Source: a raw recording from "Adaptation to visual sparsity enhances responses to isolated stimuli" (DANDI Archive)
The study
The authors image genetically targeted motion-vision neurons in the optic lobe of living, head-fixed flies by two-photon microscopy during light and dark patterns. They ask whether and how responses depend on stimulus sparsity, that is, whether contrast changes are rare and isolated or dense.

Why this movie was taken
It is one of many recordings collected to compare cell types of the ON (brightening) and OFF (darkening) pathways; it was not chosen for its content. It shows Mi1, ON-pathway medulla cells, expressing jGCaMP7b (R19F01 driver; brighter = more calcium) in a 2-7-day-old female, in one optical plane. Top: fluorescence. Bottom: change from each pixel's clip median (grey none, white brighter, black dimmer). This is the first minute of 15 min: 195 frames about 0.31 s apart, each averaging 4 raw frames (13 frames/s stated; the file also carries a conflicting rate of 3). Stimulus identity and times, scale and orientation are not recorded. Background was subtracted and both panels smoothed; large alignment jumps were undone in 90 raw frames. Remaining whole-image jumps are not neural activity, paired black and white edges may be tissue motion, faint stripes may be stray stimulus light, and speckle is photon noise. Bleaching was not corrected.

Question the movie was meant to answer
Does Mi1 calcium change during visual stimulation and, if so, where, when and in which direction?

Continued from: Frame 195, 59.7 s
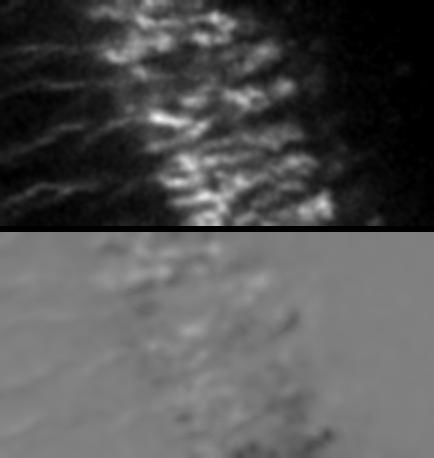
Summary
Mi1 neurons carry ON signals through successive columns of the medulla. In other work, brightening hyperpolarizes L1, inhibition of Mi1 through GluClα and the GABA receptor Rdl is rebalanced (PMC6845231), and Mi1 depolarizes, takes up calcium and excites T4. Here the arbors keep their arrangement all minute, but displacement often masks what their calcium does. The neuropil shifts briefly at 1.2, 4.0, 18.5 and 29.8 s and stays displaced from about 5.2 to 9.5 s, through brain movement, alignment error or both.

Followed through these shifts, calcium changes in three ways. From about 4.3 to 17.5 s it rises and falls every 2 s (taking 13 frames/s as correct), with seven peaks at 4.3, 6.2, 8.3, 10.2, 12.3, 14.5 and 16.3 s. The rhythm then stops. Slow decreases follow in the ring-shaped arbor's half, around 23 to 24 s and 32 to 38 s. Faster changes also travel along the band: away from the ring-shaped arbor near 28 s and 55 to 57 s, and toward it near 38 and 48 s.

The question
Yes: Mi1 calcium changes in both directions. In the 2 s rhythm the half with the persistently raised varicosity and the thin neurites brighten by about 30% from trough to peak, the ring-shaped arbor's half by about 12%. Position does not follow the rhythm. At 38.2 to 38.8 s a rise, and at 56.0 to 57.2 s a fall of up to 39%, cross the band column by column.

The changes are very probably visual. Two other Mi1 flies recorded from their first minute, one with a calcium and one with an acetylcholine indicator, share the rhythm, and in the second stray light brightens in step with the peaks. That is the ON direction. Stimulus times for this fly remain unrecorded, depth shifts add to some changes, and sparsity cannot be tested here.

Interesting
1. Calcium changes travel along the band in about 0.6 to 1.2 s, in both directions. Edges moving across the retinotopic map would do this, and I am fairly confident of the order at 38 and 56 s. Aligning the full 15 min to stimulus times and mapping receptive fields would test it.

2. Columns around the ring-shaped arbor respond least to the 2 s rhythm, as little as 5% amplitude against about 9 to 16% elsewhere, yet show the slow decreases most strongly. They may view a different part of the screen or receive more lateral inhibition. I am confident of the difference, not of its cause. Full-field flashes with local spots on the same columns would separate these.

3. The displacements at 1.2 and 18.5 s are the largest and go in the same direction by nearly the same amount. A stereotyped tug could do this, but alignment error is at least as likely. Unaligned frames with simultaneous video of the proboscis and legs would tell.

